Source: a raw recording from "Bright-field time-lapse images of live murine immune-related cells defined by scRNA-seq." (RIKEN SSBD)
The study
The depositors filmed single live mouse cells, then isolated each with an automated cell picker and profiled it by single-cell RNA sequencing, which gave its type. One set covers three cell lines (T cell, leukemia, hematopoietic progenitor); another covers primary blood CD4+ T, CD8+ T and B cells.

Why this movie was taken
It is one of many recordings pairing a cell's live appearance with its sequencing-defined type; it was not chosen for a particular event. This cell was typed as the leukemia line; the three lines were apparently imaged as a mixture (inferred from the file name). Greyscale bright field, Nikon Ti2-E inverted microscope, 20x objective, one focal plane, no fluorescent marker; brightness is optical contrast and depends on focus. 30 frames, 1 min apart, 0 to 29 min. The field is a 32 x 32 µm crop, enlarged 4x to 0.08 µm per pixel with one fixed contrast, so enlargement adds no detail. The crop appears re-centred on the cell in each frame (inferred), so travel across the dish cannot be read. No treatment, stimulus or control is recorded; medium, temperature and substrate are unknown.

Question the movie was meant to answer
No specific question is recorded; what do this cell's shape, outline and internal texture look like over 29 min, and do they change?

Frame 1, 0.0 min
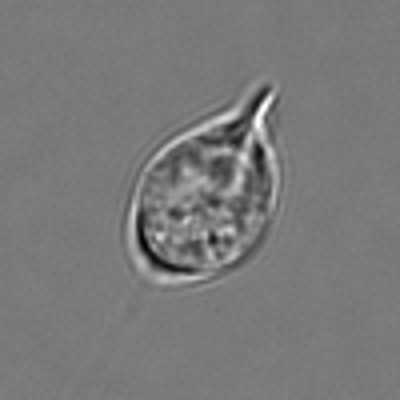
This is a single mouse leukemia-line cell, a blood-lineage cell that in culture usually sits loosely on the dish or floats. Beneath its membrane, an actin-myosin cortex under tension tends to round it up. Local actin assembly, contraction or adhesion can break that symmetry and produce lamellae, blebs or a trailing uropod. Inside, a large nucleus shares the space with mitochondria, vesicles and granules. With no stimulus or label, the recording tests only how far this machinery reshapes the cell over half an hour, and whether its appearance goes with its sequenced identity.

At the start the cell is polarized rather than round: a body about 11 by 14 µm tapers at one end into a narrow stalk roughly 3 µm long. A very faint, straight strand, barely above background, leaves the opposite, broad end. The stalk could be a uropod, a retraction fibre still stuck to the substrate, or an exploratory protrusion; the strand could be a retraction fibre too, which would make the broad end the rear. One frame, in a crop that hides travel, cannot decide. The smooth, unbroken outline and absence of blebs suggest an intact cell. Granular cytoplasm is most conspicuous at the end away from the stalk, while a smoother rounded area and ridges converge near its base, perhaps nuclear contour or membrane folds; the nucleus cannot be identified confidently.

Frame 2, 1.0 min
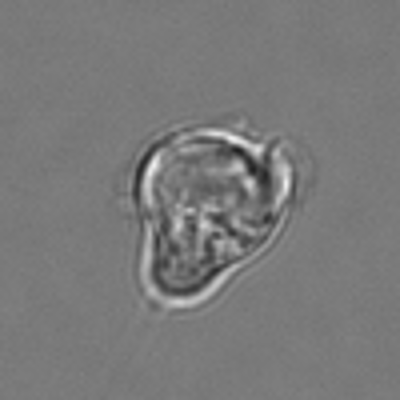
The leukemia cell has rebuilt its shape within one minute, so its polarity is active rather than a fixed teardrop. It has largely withdrawn the stalk, leaving a short hooked lip and a cleft beside a rounded dome, while the opposite end has narrowed into a blunt lobe about 5–6 µm wide. Myosin contraction around the cell probably drew the stalk in and raised internal pressure, pushing cytoplasm into the lobe where the cortex gave way. Texture reaching into the lobe fits cytoplasmic flow better than a thin actin sheet or a fresh, organelle-free bleb.

Loss of the stalk as the far end extends would suit a retracting rear, but two faint signs point the other way: thin veils, probably ruffles, fringe the dome on the stalk side, and the straight strand still leaves the tip of the lobe. If it is a retraction fibre, the lobe marks the rear and the stalk was a protrusion at the front. The re-centred crop hides the travel that would settle this. The smooth region now fills much of the dome, with granular cytoplasm crowded between it and the lobe; this is probably the nucleus, still unconfirmed without a label.

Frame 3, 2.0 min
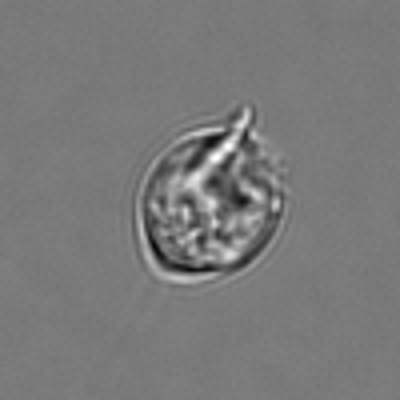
The cell has taken back its blunt lobe and drawn into a compact body about 12 µm across, so the lobe was a short-lived bulge rather than the start of sustained advance. Cortical tension probably reabsorbed it, pushing granular cytoplasm back into the body, where the texture is now spread more widely.

At the opposite end, where the hooked lip and cleft were, the cell now carries a straight ridge about 8 µm long that crosses the body and projects some 2 µm past the edge. It is probably a membrane fold or ruffle stiffened by actin, perhaps the lip folded across the upper surface. A cell tilted to show its stalk from another angle would look similar. The ragged, faint margin beside it suggests thin ruffling membrane, partly out of focus.

The renewed projection fits the stalk end being a site of repeated protrusion, and the faint strand still leaves the other end. The smooth dome is no longer distinct, so its identity as the nucleus is less secure.

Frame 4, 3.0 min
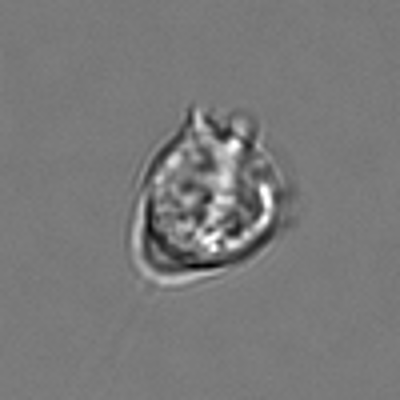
The cell is again protruding at opposite ends. The straight ridge has broken up within a minute, so it was probably a transient membrane fold rather than a lasting structure. In its place are a pointed spike about 2 µm long and, some 4 µm away, a rounded knob about 2 µm wide, with a notch between them. The knob could be a small bleb, where pressure lifts membrane off weakened cortex, or the old ridge seen end-on. The spike could be an actin-supported projection or a tether under tension.

At the opposite end, roughly where the lobe formed earlier, the cell has opened a smooth cap up to 2 µm deep that granules have not entered, bounded inside by a dark line. That fits a broad bleb leaving its old cortex behind, or an actin-rich lamella that excludes organelles; one frame cannot decide. Repeated protrusion here suggests this pole is more persistent than I allowed at 2 min, though rolling remains possible.

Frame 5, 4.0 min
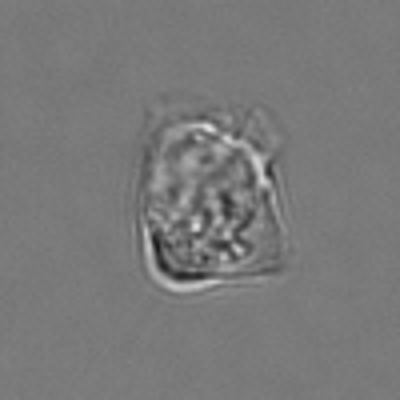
The cell has spread a thin lamella beside the pole that carried the smooth cap. A clear triangular sheet, about 3 µm wide at its base, now fills a sharp corner that was rounded a minute ago. Pressure alone would bulge the membrane outward, so the straight edges and near absence of granules favour an actin-supported sheet stretched between the body and a corner, perhaps anchored to the dish. Next to it, granular cytoplasm has nearly filled the former cap, so that cap was either invaded by cytoplasm or drawn back against the body.

At the opposite end, the spike and knob have given way to faint, folded veils beyond a bright body margin. These look like thin ruffles partly out of focus, which weakens the bleb reading of the knob. Granules again gather toward the lamellar pole, leaving a smoother region behind that may contain the nucleus. Weaker internal contrast could mean flattening or a focus change, and rolling is still possible.

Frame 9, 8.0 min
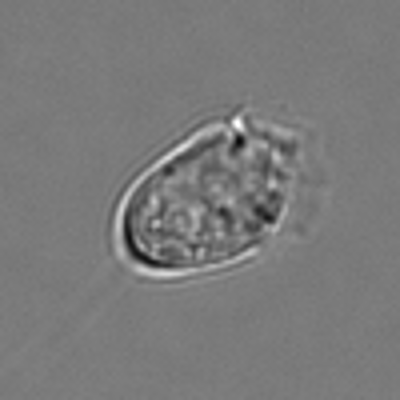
The cell has settled into a steadier polarity, with one end ruffling and the other smooth. The ruffled end was rebuilt every minute, from a faint veil with a spike at 5 min to a notched crown, two spread veils by 7 min, and then a small knob and faint folds. Such turnover fits actin assembling, folding and collapsing in thin membrane better than pressure-driven blebs; in other cells, linear ruffles form within about a minute and fold back toward the cell centre (PMC11507850). The clear lamella was gone by 5 min, when the granular end bulged into a blunt lobe about 6–7 µm wide behind a deep waist. Like the lobe at 1 min, it was mostly reabsorbed by the next minute, leaving a smooth, rounded margin. The body has lengthened to about 16 by 10 µm, probably squeezed by cortical contraction.

The faint straight strand, present since the start, still leaves the smooth end and now runs some 10 µm outward. It is probably a retraction fibre, which would make that end the rear and the ruffled end the front, as in migrating leukocytes with a lamellipodium in front and a uropod behind (PMC2808253). The hidden travel leaves this inferred. Granules mostly stayed toward the smooth end, as endo-lysosomes do in migrating T cells (PMC13503823), but now look more dispersed, and the nucleus remains unconfirmed.

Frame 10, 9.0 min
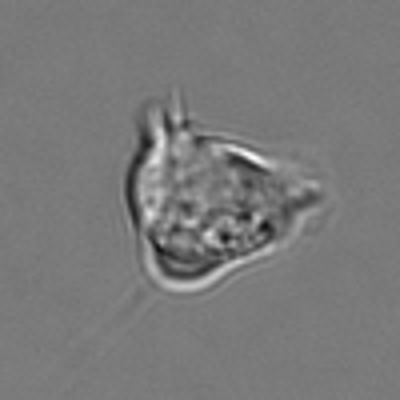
The cell has split its protruding side in two while keeping its strand-bearing end smooth. The former ruffled end has gathered into a cone about 3 µm long, while two slender, parallel projections of similar length rise from a second corner on the flank. They could be actin-bundle spikes or tethers drawn out as membrane retracts. Competing sites of actin assembly probably explain the two corners, so the front is less settled than the rear. The edge contrast along that flank has flipped, suggesting it lies at a different height, so tilting may account for part of the change.

The smooth end has opened a granule-poor cap about 2 µm deep, with a dark inner line that may be old cortex, as at 3 min. Its rounded edge favours a pressure-driven bleb over a sheet. The strand still meets this end at the same angle despite the reshaping, which supports a retraction fibre, though a bleb there shows that the rear cortex can also give way. Coarse granules crowd between cap and cone.

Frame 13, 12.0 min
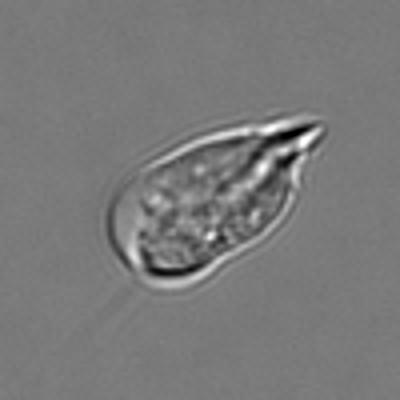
The cell has gone back to a single axis, replacing its competing corners with a body about 19 by 10 µm that runs from a pointed tip to a broad, clear cap. First, the cone was absorbed into a smooth lobe while the slender spikes collapsed into a ruffled clump, leaving a notch between the two regions. By 11 min cortical tension had probably pulled everything into an oval, with faint ruffles at one end; within another minute that end had drawn out into the tip. Ridges converging there look like membrane gathered into pleats by contraction, much as at the first stalk.

The 9 min cap kept its clear zone for about a minute before granules filled it, which supports a bleb. The new cap, about 2.5 µm deep, opened beside it and could be another bleb or an actin-rich lamella. The strand held the same direction throughout and stayed clear at 11 min, when its end of the cell was broadly rounded, so it does not need a sharp corner to appear. A fibre holding that pole therefore fits better than an optical streak, making the pleated tip the likelier front, although the cap shows that protrusion also occurs beside the strand.

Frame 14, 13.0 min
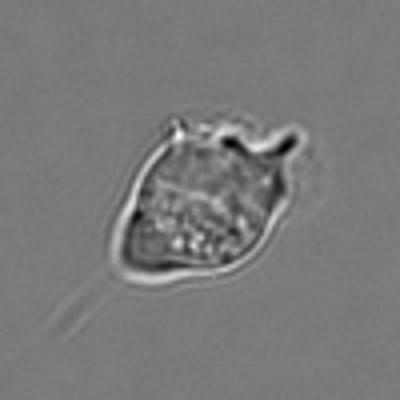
The cell has opened its pleated tip into a ruffling margin about 10 µm wide, so the pleats were gathered membrane that could be quickly redeployed. A small spike marks one corner, faint knobs and folds lie between, and a hooked projection about 2.5 µm long marks the other. Actin has probably reassembled at several sites along this end as contraction eased, although tilting could also expose it more broadly.

At the opposite pole, the 12 min cap has been filled or withdrawn, leaving a thick, smooth margin. Its short life fits a bleb. A granule-poor pocket now occupies the corner facing the strand, which is at its clearest so far: a core flanked by a line on each side, strongest over about 6 µm. That pattern fits a single thin fibre slightly out of focus better than two fibres, and favours a tethered rear.

Coarse granules band across the middle toward that pole. A thin line separates them from a smoother area behind the ruffles, possibly the nuclear edge or a surface fold.

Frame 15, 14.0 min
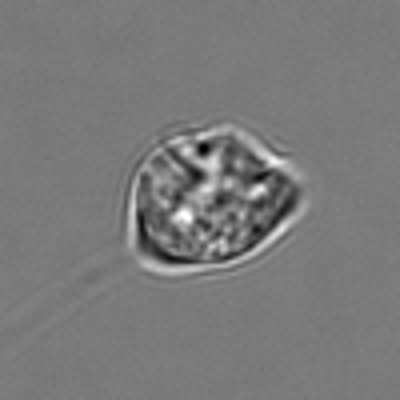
The cell has taken in its whole ruffling end within a minute, becoming a compact body about 14 by 12 µm with a smooth margin and two blunt corners. Cortical contraction probably overtook actin assembly and drew the loose membrane back. Part of it may have folded over the upper surface: dark, oblique bands and a round spot about 1 µm wide now lie just inside the former ruffled edge. The spot could be a knob seen end-on or a vacuole, perhaps a macropinosome closed by the ruffles, but one frame cannot show uptake.

Coarse texture now fills the smooth area behind the ruffles, so the line I considered a nuclear edge was more likely a surface fold, unless the cell tilted.

The strand has swung by about 10° with the cell and now runs at least 12 µm, beyond the crop. Its dark core between two brighter lines some 2 µm apart fits one fibre slightly out of focus. It may have been paid out as the cell moved away, but travel cannot be read here.

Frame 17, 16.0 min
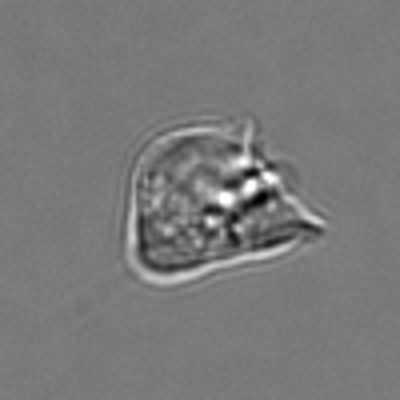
The cell has restarted its ruffling cycle, with a brief veil giving way to folding and contraction. By 15 min it had become a rounded dome with overlapping ruffles on one flank and a faint veil about 3 µm wide beyond it, probably thin, actin-driven membrane partly out of focus. A minute later the veil had gone, leaving a spike nearly 3 µm long and a pointed corner with lengthwise pleats. Strong ridges now run some 6 µm from the flank toward the cell's middle, probably membrane drawn inward by contraction and heaped over the upper surface; a deep cleft would look similar.

The round spot and oblique bands at 14 min had vanished by 15 min, favouring transient folds over a vacuole, though a focus shift could hide one. The strand is fainter but still meets the smooth end at nearly the same angle in both frames, so it has probably drifted in focus rather than detached. That end stays smooth while ruffles form opposite, which keeps the front-rear reading intact.

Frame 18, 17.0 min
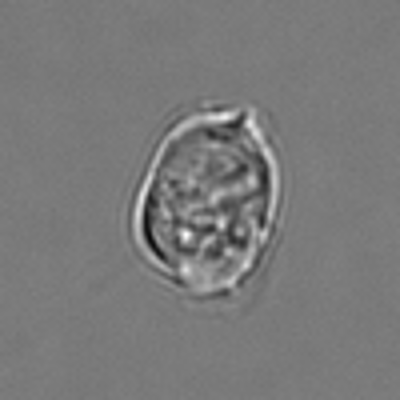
The cell has withdrawn its pleated corner and smoothed its surface, becoming an egg-shaped body about 15 by 11 µm. Cortical contraction probably pulled the corner in, while the heaped membrane was redistributed over the body. The strong ridges have faded to weak oblique bands in roughly the same area, which fits folds flattening out or a shallow cleft closing, though tilt or a focus change could also soften them. The spike is now only a small beak beside a notch, perhaps its collapsing base.

At the end opposite the beak, the cell has opened a pale, granule-poor cap about 5 µm wide and 2.5 µm deep. The thick bright margin breaks off on both sides of it, and coarse granules crowd behind it. This fits a bleb filling through weakened cortex, but its reversed edge contrast could equally mark a thin lamella at another height. The strand, faint and short, still leaves the neighbouring smooth flank in its 16 min direction. The cap has therefore opened beside the tethered site, more likely a new protrusion than the result of the whole cell rolling over.

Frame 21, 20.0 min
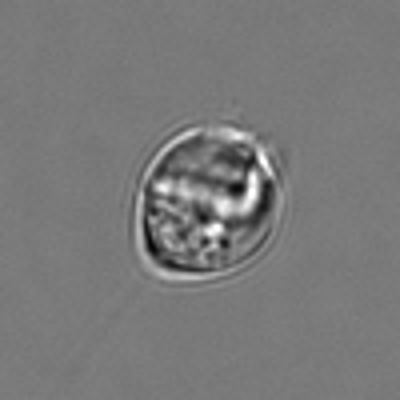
The cell has run another full ruffling cycle, spreading membrane and then hauling it back, and is now a compact body about 12 µm across. By 18 min the granule-poor cap had gone, which fits a short-lived bleb, and the beak end had opened into a faint veil and two spikes up to 3.5 µm long, probably actin-supported. A minute later the spikes were a stub within the veil and the body tapered the opposite way, toward the strand, with coarse granules there and a smoother, rounded area, possibly the nucleus, behind the ruffles.

Now almost nothing projects; a strong hooked ridge about 9 µm long crosses the body just inside the former ruffled end. Contraction has probably folded the veil over the upper surface, as at 14 and 16 min, though a cleft or a tilt could look similar.

The strand leaves the smooth end in all three minutes, turning only slightly as the body's axis turns. With ruffling again opposite it, the front-rear axis gains support.

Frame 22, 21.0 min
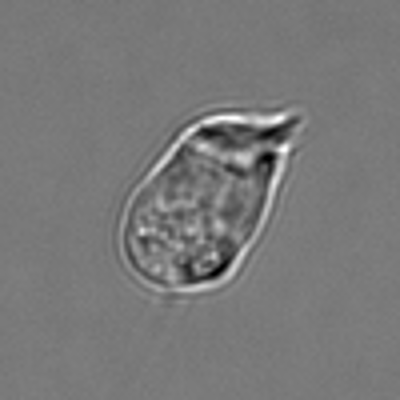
The cell has broken out of its compact shape, stretching into a teardrop about 19 µm long and 10 µm wide with a pointed beak some 3 µm long at the ruffling end. Actin assembly there has probably pushed out again while side-to-side contraction lengthened the body. The strong hooked ridge has weakened to a band about 5 µm long across the beak's base, and pleats run into the tip, so the folded membrane was probably partly drawn out into the beak. A tilted cell turning its narrow end into view would look similar.

The beak recalls the opening stalk and the 12 min tip, suggesting that this pole alternates between spreading and gathering its membrane. Coarse granules still lie toward the smooth, rounded end, with finer texture behind the ridge, but no nuclear boundary is clear.

The strand is faint and has turned by only about 10°, still leaving the smooth end opposite the beak. That suits a fibre at the rear that follows the body, with the beak at the front, although travel itself stays hidden.

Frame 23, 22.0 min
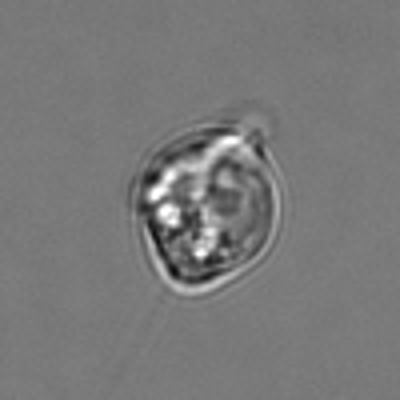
The cell has hauled its beak in within a minute, shortening from about 19 µm to a compact body roughly 14 by 12 µm. Cortical contraction probably overtook protrusion again, and the smaller footprint suggests that the cell rounded up and grew taller. Thickening or a focus shift could also explain the bright clumps, 1–2 µm wide, where finer granules lay before, so they need not be new vacuoles.

Only a stub and a faint, out-of-focus tuft about 2 µm wide remain near the beak site. Beside them, a broken ridge some 9 µm long runs just inside the edge, with a granule-poor rim up to 2–3 µm wide beyond it. The ridge is probably beak membrane folded back, as at 20 min, with thin ruffle outside, though a bleb beyond old cortex would look similar.

A smoother, curved-edged region now fills one flank, possibly the nucleus. The opposite end has narrowed into a blunt corner, where the strand continues in the same direction as a minute ago, as expected of a fibre still attached at the rear.

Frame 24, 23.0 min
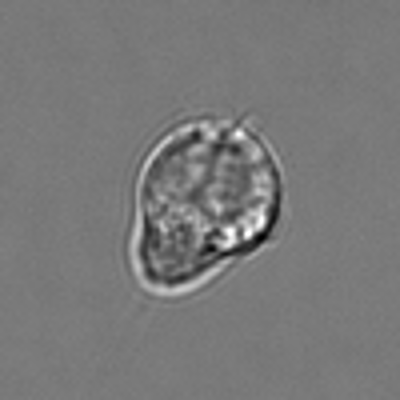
The cell has pushed its strand-side corner out into a blunt lobe about 6 µm wide, leaving a shallow waist between it and a rounded dome about 11 µm across. Contraction around the dome or waist probably squeezed cytoplasm into this end, as at 1 and 5 min. Fine granules fill the lobe right up to its thick, smooth margin, which fits bulk flow better than a fresh, organelle-free bleb or a thin actin sheet.

At the ruffling end, the broken ridge and clear rim have gone, leaving small knobs and a thin spike about 1.5 µm long, so the folded membrane has probably been smoothed into the dome's surface. Bright clumps now line the opposite flank, beside a dark, thickened edge. Moved organelles or folds could explain them, but the altered edge contrast makes tilting, or rolling about the long axis, a serious alternative.

The dome's broad, softer-textured interior may contain the nucleus, but the smooth flank region I suggested at 22 min has not persisted there. The strand is very faint but still leaves the tip of the lobe, so this bulge is probably at the rear rather than a new front.

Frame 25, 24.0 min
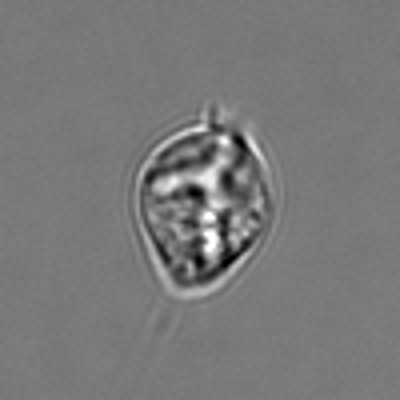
The cell has taken back its strand-side lobe and erased the waist, becoming a smooth, tapered body about 13.5 by 11 µm. Cortical tension probably returned the squeezed-out cytoplasm to the body, so this lobe, like those at 1 and 5 min, was a brief bulge rather than an advance.

Strong branching ridges now cross the formerly soft-textured dome and converge near a stub about 2 µm long, with a faint tuft beside it at the ruffling end. As contraction reduced the outline, surplus membrane probably buckled into folds over the upper surface. Grooves in a lobed nucleus or a focus change could also contribute. The bright flank clumps have given way to a bright column nearer the midline, which fits the cell rolling about its long axis, though organelles may have shifted.

The strand is clearer again, in the same direction, as the lobe narrows to a blunt corner. A change of focus or tension could sharpen it; its clarity has not followed the corner's sharpness, since it was just as plain at the rounded end at 11 min.

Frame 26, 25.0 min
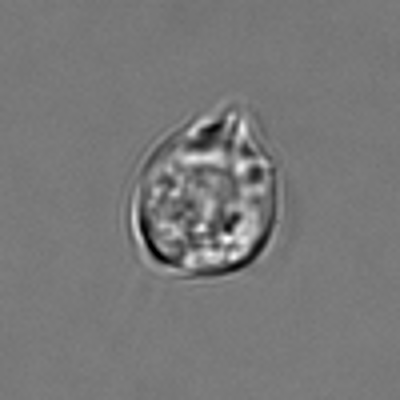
The cell has reversed its taper within a minute, rounding off the strand-side corner and drawing the ruffling end into a pointed cone about 3 µm long. The branching ridges over the dome have gone, leaving a short bar about 4 µm long at the cone's base and pleats running into its tip. Surplus membrane folded on the upper surface was therefore probably pulled out into the cone by renewed actin assembly, as with the 21 min beak, though tilting could also reveal the tip. Such rapid loss makes my suggestion of grooves in a lobed nucleus less likely.

With the ridges cleared, a curved line partly outlines a finer-textured central area about 5–6 µm across, with coarse granules beside it and packed toward the rounded end. This could be the nucleus, but earlier candidates did not persist. A dark spot about 1 µm wide near the cone's base may be a vacuole or a fold.

The strand is fainter but still leaves the rounded end in the same direction, opposite the cone, so it has probably drifted in focus or slackened rather than detached.

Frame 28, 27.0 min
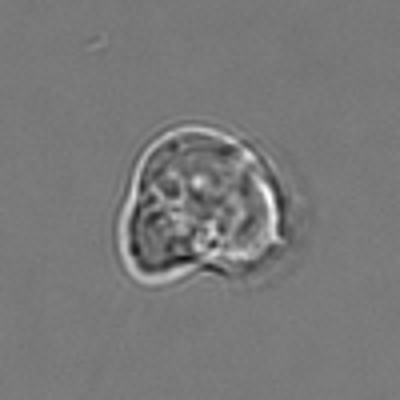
The cell has withdrawn its cone and moved its membrane activity about a quarter-turn around the body, while pushing out a strand-side lobe for the fourth time. By 26 min contraction had probably rounded it to about 12 by 13 µm, with a beaded ridge some 9 µm long along one flank and a faint tuft beside it. A minute later the ridge is a smoother arc about 5 µm long ending in a small spike, with a faint veil up to 2.5 µm wide beyond, probably actin-driven ruffles partly out of focus. Protrusion has probably switched sites, because the strand kept its direction; tilting, or rolling about the long axis, could still explain the altered edge contrast.

The lobe, about 6 µm wide, is set off by a notch and holds granular cytoplasm, so squeezed-in flow again fits best. The strand was clear at the narrow corner at 26 min and is fainter on the lobe now, consistent with a rear that bulges without letting go. The curved line at 25 min has not persisted as a nuclear edge.

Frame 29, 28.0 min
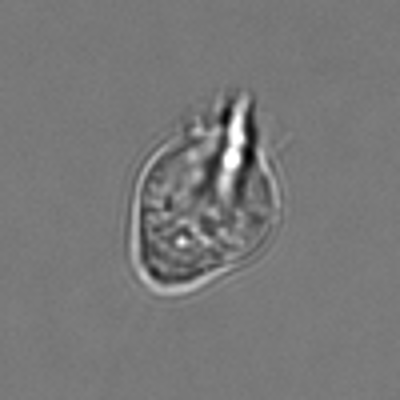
The cell has taken back its fourth strand-side lobe, again without a sustained extension. The notch is gone, and granular cytoplasm fills a tapered body about 12 by 13 µm, probably returned there by cortical tension. The arc, spike and veil have gone from the flank, and surface activity is again opposite the blunt corner, so the quarter-turn seen at 27 min was brief.

At that end a straight, beaded ridge about 8–9 µm long now crosses the body and projects some 3 µm past the margin, with a small tuft beside it and a faint hair nearby. Its length and position resemble the 2 min ridge, so it is probably a membrane fold or ruffle gathered by contraction and stiffened by actin, standing steeply enough to focus light. It is among the strongest ridges so far, comparable at its peak with those at 16 and 24 min. Because it is so straight, a foreign fibre or particle lying on the cell is an alternative; one frame cannot decide. Tilting could also have brought a fold into view. No nuclear boundary is clear.

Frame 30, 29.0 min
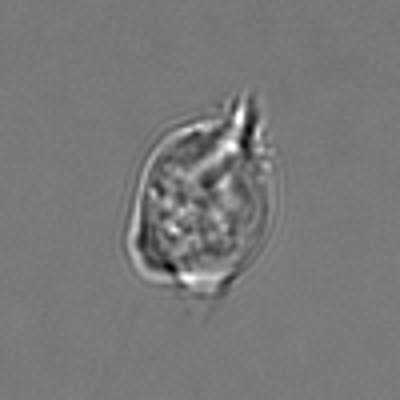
The cell is loosening its folded end while its cortex seems to give way at the other. The beaded ridge has bent by roughly 45° into two arms: the outer still projects about 3 µm, while the inner, about 4 µm long, has swung aside and lost contrast. Such bending and fading favours a membrane fold over the stiff foreign fibre I considered at 28 min, though a flexible strand is not excluded. Small knobs beside it suggest ruffling membrane.

Near the blunt corner, the cell has opened a pale, granule-poor cap about 4.5 µm wide and nearly 2 µm deep, with the thick margin broken on both sides. As at 17 min, this fits a bleb through weakened cortex, perhaps driven by contraction elsewhere, but a thin lamella would look similar.

Granules are spread more evenly and no nucleus is distinct. The recording ends with the cell still reshaping each minute and the faint strand still leaving the end opposite the fold. Its repeated ruffling and withdrawal show an active, polarized cortex; whether the cell also travelled cannot be read from a re-centred crop.

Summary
This leukemia cell appears to balance two systems: actin assembly that pushes out thin membrane, and a contractile cortex that pulls the cell round. Neither was labelled, so both are inferred from shape. The cell began as a stalked teardrop (0 min) and changed shape almost every minute. One end repeatedly spread into veils and spikes, gathered into pleated tips, then withdrew, leaving ridges probably folded over the body. It ruffled by 8 min, stretched to a tip at 12 min, reopened at 13 min and was compact at 14 min; similar cycles followed around 15–17, 18–20, 21–22 and 25–26 min. The opposite end usually stayed smooth and carried a faint strand from first frame to last. It bulged into granular lobes (1, 5, 23 and 27 min) that were soon reabsorbed, and it or the flank beside it opened brief clear caps (3, 9, 12, 17 and 29 min), several probably blebs. At 29 min the cell was still reshaping, with no sign of division or disintegration. The strand-bearing end is probably the rear and the ruffling end the front, but travel is hidden, and tilting or rolling about the long axis may explain some changes.

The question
The movie partly answers it. Shape and outline change clearly: the cell ranges from a stalked teardrop (0 min) through a long oval with ruffles at one end (8 min), a pleated corner (16 min) and a waisted body (23 min) to a compact, folded cell with a clear cap (29 min). Its footprint varies from about 110 to 145 µm². Its outline is typically smooth around most of the body and irregular at one end. Internal texture stays granular, but granules shift and strong ridges come and go; folding, focus and rolling cannot be fully separated. No nucleus was reliably identified. Three other leukemia cells from the same dataset also ruffled and reshaped, though one was round for several minutes, whereas one T-line cell and one progenitor changed outline about half as much per minute. So few cells cannot show whether the behaviour is typical of each line.

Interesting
First, ruffling kept returning to roughly the same side, despite brief switches (17 and 27 min), and the strand kept within about 35° of one direction. This argues for a lasting front-rear polarity, perhaps with a local attachment, and against free tumbling. Confidence is moderate; fluid flow could also fix a direction. Uneven optics are unlikely, because the same kind of axis pointed elsewhere, and turned, in another leukemia cell. Uncropped tracking with actin and myosin reporters, repeated after rotating the dish, would test it.

Second, ridges on the body tended to appear as projections withdrew and weaken as tips extended (20 to 21, 24 to 25 min). Across the movie, interior contrast was higher when the footprint was smaller (rank correlation about −0.6). Folds may store membrane for quick reuse. Confidence is low to moderate, since a taller cell, tilt or focus could raise contrast too. Fast three-dimensional imaging with a membrane dye, with and without actin or myosin inhibitors, could measure surface area.

Third, the strand left the smooth end throughout, clearest at 10–14 and 24 min, and its clarity did not depend on how sharp that corner was. It is probably one slightly defocused retraction fibre or membrane tether: a similar line in another leukemia cell swung round with the end opposite its ruffles, which a fixed optical streak would not do. Confidence is moderate; whether it is under tension or attached to the dish is unknown. Membrane labelling, focal stacks and laser cutting to look for recoil would decide.

